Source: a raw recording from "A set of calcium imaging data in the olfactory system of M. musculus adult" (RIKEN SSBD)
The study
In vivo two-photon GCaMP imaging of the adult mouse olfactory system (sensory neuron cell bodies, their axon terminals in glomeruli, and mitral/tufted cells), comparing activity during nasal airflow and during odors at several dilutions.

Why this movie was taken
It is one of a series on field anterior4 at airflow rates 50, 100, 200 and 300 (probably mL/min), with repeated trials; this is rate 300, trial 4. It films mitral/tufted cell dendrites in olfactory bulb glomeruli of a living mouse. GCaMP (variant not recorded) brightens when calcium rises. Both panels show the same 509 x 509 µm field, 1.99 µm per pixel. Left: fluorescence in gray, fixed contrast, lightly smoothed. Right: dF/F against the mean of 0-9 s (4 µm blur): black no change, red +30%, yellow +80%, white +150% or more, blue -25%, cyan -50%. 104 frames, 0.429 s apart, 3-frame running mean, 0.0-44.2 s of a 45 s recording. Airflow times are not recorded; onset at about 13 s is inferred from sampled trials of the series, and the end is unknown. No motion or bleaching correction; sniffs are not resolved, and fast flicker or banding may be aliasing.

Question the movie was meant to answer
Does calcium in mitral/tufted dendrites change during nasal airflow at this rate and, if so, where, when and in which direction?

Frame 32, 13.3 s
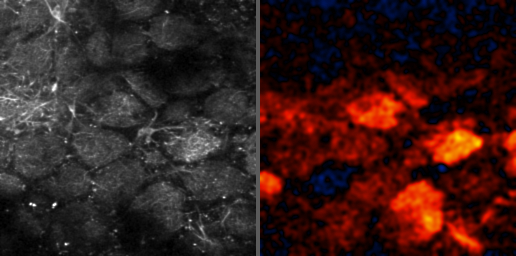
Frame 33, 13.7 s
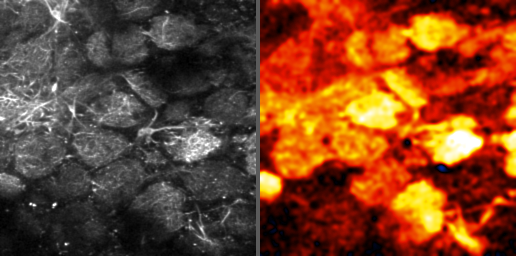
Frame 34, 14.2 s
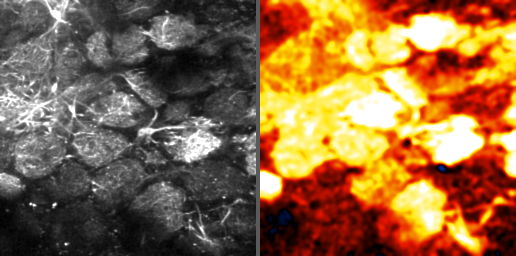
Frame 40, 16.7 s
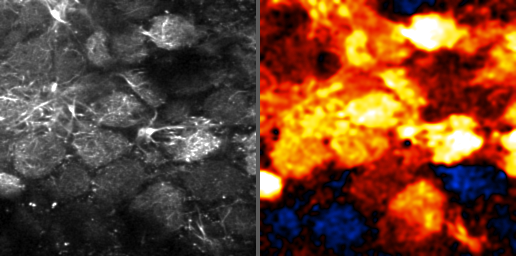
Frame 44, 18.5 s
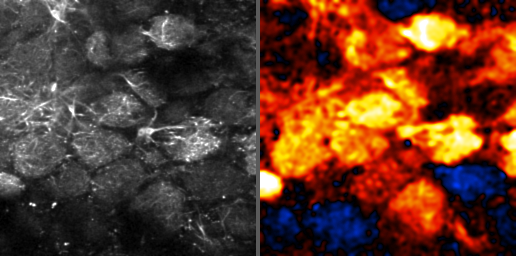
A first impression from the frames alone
One juxtaglomerular body has the opposite sign to its surroundings: unresponsive or below baseline during airflow, then excited after offset. Frames: the body that brightens to about +25-33% at 26-28 s lies, as far as I can resolve, at the same spot as a dark hole seen from 13.3 s to about 24 s. The hole's centre is at or below baseline while tissue around it is strongly raised, so scattered light should have pushed it up. The notes describe the late brightening but never link it to this hole. The spot looks weakly negative again around 36-38 s. Knowledge: juxtaglomerular cells are diverse, and many receive strong inhibition. Inference: this may be an OFF cell, inhibited while its neighbours are driven and released at offset, perhaps a different cell type from the mitral/tufted tufts. The main alternative is a bright body moved out of focus during airflow and back in afterwards.

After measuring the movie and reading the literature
One neuron hushed by airflow, rebounds when it stops
In one mouse's olfactory bulb, one small, spontaneously active nerve cell dims while strong air flows through the nose and its neighbours brighten, then brightens above its usual level as the neighbours' response ends, in all four trials at the strongest airflow rate.

Strong nasal airflow lights up most of this patch of olfactory bulb. The first reader noticed one small body, tucked under a branching tufted cell, that stays dark in the dF/F panel and brightens only afterwards, and suspected an OFF cell. What could not be tested comes first: there is no structural channel, cell label, electrical recording or airflow trace, so inhibition, true rebound and cell type are inferred.

Hole and late body are one object: a bead about 9 um wide, visible at rest. In 4 of 4 trials at rate 300 its raw light falls 7-20% during late airflow, while the tissue around it brightens, and rises 22-41% at offset. Each change lies outside every same-length quiet window of its own trial. Margins are thin for the raw dip in trial 4 and the rebound in trial 3. At the onset peak the raw core is above baseline in two trials.

It behaves as a neuron. Its spontaneous flicker, taken from quiet periods only, picks out a soma, a thin bent process and a varicosity, and leaves out the tufted cell beside it; soma and varicosity flicker together in 6 of 6 movies. The varicosity also dims during airflow in 4 of 4 rate-300 trials and brightens at offset in 3. The flicker falls below every quiet window in 3 of 4.

The rebound comes at 24.0-24.9 s, as the tuft response collapses. At rate 200 (one trial) there is a rebound but no dip beyond noise; at rate 50 (one trial) there is neither, and the cell is brighter during flow.

Processing is unlikely to have produced this. The 3-frame mean, smoothing and gamma apply equally to quiet periods, the bead is unsaturated at rate 300, and the raw dip does not depend on background subtraction. The six-movie mean sharpens the cell's outline; in single movies the thin process is clear in 4 of 6. A focus shift remains possible: the structural match drops after offset, a few other processes brighten together, and some puncta vary.

The kind is known. PMC3578271 found juxtaglomerular cells inhibited by odor, continuously active, some with rebound firing, and a few that switched sign as odor strengthened. Clean-air inhalation suppresses some superficial tufted cells. What is left as new is this pattern with the airflow stimulus, in one cell of one field. The probable source paper could not be read. A neat example, not a discovery.

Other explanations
Focus shift: about 10%. For: several other processes brighten at the same time, structural match drops after offset, xy drift reaches about 1 px in trial 3, and no structural channel exists. Against: shifts otherwise <=0.35 px, static puncta mostly within about 15% (though some moved more, down to 0.64 late in trial 3), match stays low late in trials 2 and 3 when the rebound is over, and timing repeats 4/4.
Display artefact (bright baseline bead gives a low ratio): rejected; absolute light falls and then exceeds baseline.
Two different objects: rejected.
Coincident spontaneous transients: under 3% for 4/4, though in trial 3 a later spontaneous transient (95.1) is as large as the rebound (92.8).
Neuropil subtraction creating the dip: rejected; the raw dip is present in 4/4, though it is smaller (-7 to -20%).
Active OFF excitation rather than release or rebound from inhibition: about 30% within the real-signal reading; not separable here.

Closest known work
PMC3578271 (opened), the nearest: odor responses of mouse juxtaglomerular cells in vivo; 85% ON, 12% INHIBITED, 3% OFF. All 7 recorded inhibited cells were continuously active, calcium fell with firing, 4/7 showed rebound firing at odor end, and 8 of 492 ON cells became INHIBITED at higher concentration. Same: spontaneous activity, drop, rebound. Different: odor, not airflow. Left as new: the same pattern with the airflow stimulus, in one cell, plus its process map.
PMC6597857 (opened): clean-air inhalation suppressed 21 of 231 superficial tufted and 2 of 89 mitral cells. Same: odor-free suppression. Different: per inhalation; no sustained dip with offset rebound in the passages read.
PMC13116878 (opened in part): airflow drives basal glomerular activity; no such cell in the passages read.
PMC6397952 and PMC6620393 (openings only): ON/OFF-like mitral/tufted cells for concentration change; vasopressin cells inhibited by nerve stimulation in slices.

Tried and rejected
The first script failed on an import; the a check script stopped before its size printout, redone in checks. A neighbouring body (x181, y167) was tried as a second example: it varies between trials and is not a repeat. Five of 315 spots, including this one, gain >15% from dip to offset in 4/4 trials; the others were mostly dim or not clearly suppressed. The spot across the tufted cell (x150, y122) is not claimed as part of this cell (r 0.25). A dip at rate 200 was dropped after a check, and quieting was narrowed from 4/4 to 3/4 trials. Rate 100 and other rate-50/200 trials were not opened.

